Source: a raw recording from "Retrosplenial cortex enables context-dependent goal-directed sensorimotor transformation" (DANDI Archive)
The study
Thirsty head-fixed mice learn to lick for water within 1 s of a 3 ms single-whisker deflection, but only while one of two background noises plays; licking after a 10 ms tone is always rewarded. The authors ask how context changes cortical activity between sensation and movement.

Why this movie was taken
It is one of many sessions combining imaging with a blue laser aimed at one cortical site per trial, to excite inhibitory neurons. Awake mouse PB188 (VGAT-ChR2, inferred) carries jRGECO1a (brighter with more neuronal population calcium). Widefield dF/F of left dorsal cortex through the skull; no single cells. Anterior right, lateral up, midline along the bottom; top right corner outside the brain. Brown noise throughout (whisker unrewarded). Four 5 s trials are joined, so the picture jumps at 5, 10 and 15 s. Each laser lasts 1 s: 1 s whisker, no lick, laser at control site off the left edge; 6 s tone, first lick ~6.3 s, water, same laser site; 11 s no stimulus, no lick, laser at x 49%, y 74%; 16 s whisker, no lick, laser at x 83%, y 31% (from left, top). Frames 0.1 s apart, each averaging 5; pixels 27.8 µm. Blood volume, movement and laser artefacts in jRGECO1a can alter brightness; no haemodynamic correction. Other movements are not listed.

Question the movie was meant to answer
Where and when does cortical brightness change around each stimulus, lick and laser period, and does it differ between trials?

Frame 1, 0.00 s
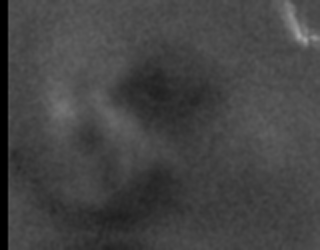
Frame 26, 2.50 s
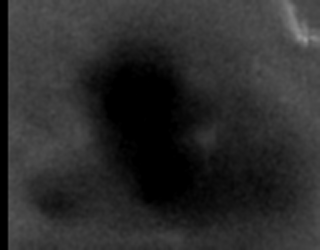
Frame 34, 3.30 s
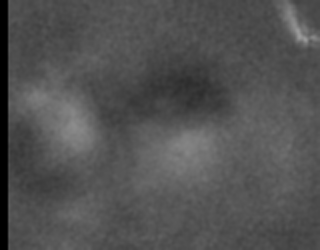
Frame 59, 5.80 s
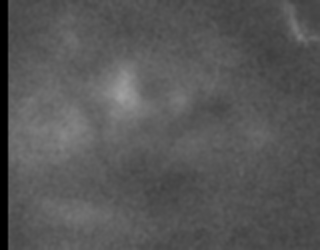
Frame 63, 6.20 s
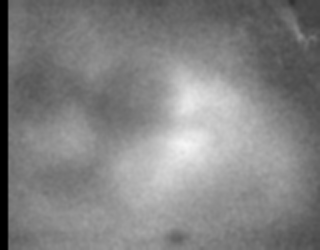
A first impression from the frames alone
All four trials open with regional lows, and somatosensory signal rises before the scheduled event. Seen: the lows at 0.0, 5.1, 10.0 and 15.2-15.3 s give way to anterior somatosensory foci by 0.8, 5.9, 10.8 and 15.6-15.9 s, just before the whisker, tone or laser. The no-stimulus trial also shows the rise. The notes treat each rise as spontaneous, but four of four trials share the timing. Inference: the mouse may anticipate the event, hear an unlisted cue such as laser positioning, or emerge from an imposed quiet period. This would change what counts as a pre-stimulus baseline and as a whisker response.

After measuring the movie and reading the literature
Pre-trial brightening in one clip does not repeat
In this clip the tongue-and-jaw part of a mouse's touch cortex brightened in the second before all four scheduled events, but only 5 of 12 trials from another session of the same mouse and from two other mice did so, so it is most likely ongoing brain activity that happened to line up.

The test that would decide this, averaging every trial of the session by trial start with face video, could not be run; only four trials a session are available. What follows is limited to 16 jRGECO1a trials in four sessions from three mice, plus controls.

Mice here must stop licking for 2-5 s before a trial. A common brightening of somatosensory cortex before every event could mean anticipation, an unnoticed rig cue, or release from enforced quiet.

The brightening is there in a narrower form. Tongue/jaw somatosensory cortex rises by 2.5-3.3% in 4 of 4 trials, and the front of the barrel field by 1.4-3.9%. Within the clip that is unusual: p=0.001-0.016 for tongue/jaw cortex, and no other common start time does it. Whisker S1 and limb cortex do not follow convincingly. The opening lows sit in different places, the tone trial has a different map, and only 2 of 4 trials are still climbing in the last half second.

It does not repeat as a rule. None of three other sessions shows it in all four trials; 5 of 12 trials rise by at least 1%, and 0 of 4 in the same mouse's second session. The 12 average -0.23% (95% CI -1.45 to +0.98). A 3% ramp added to those movies is found by the session mean in 3 of 3, although the strict four-of-four rule finds it in only 1 of 3. In the same mouse's continuous recording tongue/jaw cortex does not rise before either whisker stimulus, yet rises this large fill 21% of windows, some of them lick-related. The map is an ordinary motif, matched in 14-24% of later windows. The calcium-insensitive control shows no such rise in 4 trials, and there is no illumination step.

The best-supported account, about 75%, is ongoing activity that lined up by chance in four successive trials. Its source, including face movement, is untested. A cue from per-trial acquisition is possible, since trials are stored exactly 250 frames apart despite a 6-10 s schedule, but the other sessions speak against it.

One lead is weak: 7 of 8 unrewarded-context trials rise against 2 of 8 rewarded-context trials, but without the clip that prompted the idea p=0.15.

The source paper, in the passages read, reports no mean pre-event ramp; it subtracts the last 250 ms and studies correlations and face movement. The nearest known result, that cortex fluctuates widely before stimuli and that this adds to evoked responses, is published. What remains is an ordinary caution: in tongue/jaw cortex, single-trial baselines move by several percent.

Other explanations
(1) Trial-start cue, about 9%. SEEN: raw start frames of trials 1-3 are exactly 250 apart, 5 s at 50 Hz, although the scheduled inter-trial interval is 6-10 s. INFERRED: acquisition, and perhaps lamp, galvo or shutter, starts about 1 s before the stimulus and could warn the mouse; the Methods passages read do not say that the lamp is gated. Against: no common rise in the same mouse's other laser session (0 of 4 trials at 1% or more). Untested: rig sound and lamp timing.
(2) Anticipation limited to the unrewarded (brown-noise) context, about 6%; see novel case.
(3) Rebound from the enforced no-lick window, about 6%. The rule of 2-5 s without licks is inferred to apply in all these sessions, yet only this one has the rise. Needs face video.
(4) Baseline or illumination artefact, about 2%. F0 is one session-wide 5th percentile per pixel and the movie subtracts one further constant, so neither makes a within-trial ramp; no common onset step.
(5) Haemodynamics, about 2%. tdTomato rises at most 0.45% in tongue/jaw S1 here, but in a different mouse, so not a full exclusion.

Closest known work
Nearest: PMC6510533 (Shimaoka 2019, passages opened). Same: calcium and voltage activity fluctuates over dorsal cortex in a required still period before stimuli, without obvious body movement, and adds to evoked responses. Differs: visual task, no claim of a trial-locked rise. Left as new here: nothing established; one clip's 4/4 alignment and a post hoc context lead.
PMC7758730 (Jacobs 2020, opened): pre-stimulus widefield state in an enforced quiet period, largest effects in somatomotor cortex, mean fluorescence slightly lower before choices; measures 3-6 Hz power.
PMC8186564 (Orsolic 2021, opened): temporal expectation modulates motor cortex responses to sensory evidence while licking is withheld; not somatosensory and not a spontaneous ramp.
PMC8285666 (Esmaeili 2021, opened): whisker task with an explicit light 1 s before the whisker; the cue evoked visual/parietal responses; no S1 ramp in the passages read.
PMC13313688 (source, opened): pre-stimulus correlations, not mean level.

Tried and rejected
Lamp warm-up or splice step: no common onset step. Rise of the clip's size in every session: 0 of 3 others, with an injected-ramp check. Whole somatosensory rise: whisker S1 and limb fail. Unique spatial pattern: recurs at other times. Whole-image motion: no excess in the first second. Joins: the image usually changes more at joins than between frames within a trial, which fits real gaps and shows nothing about the rise. Context split: post hoc lead only; fails without the discovery clip.

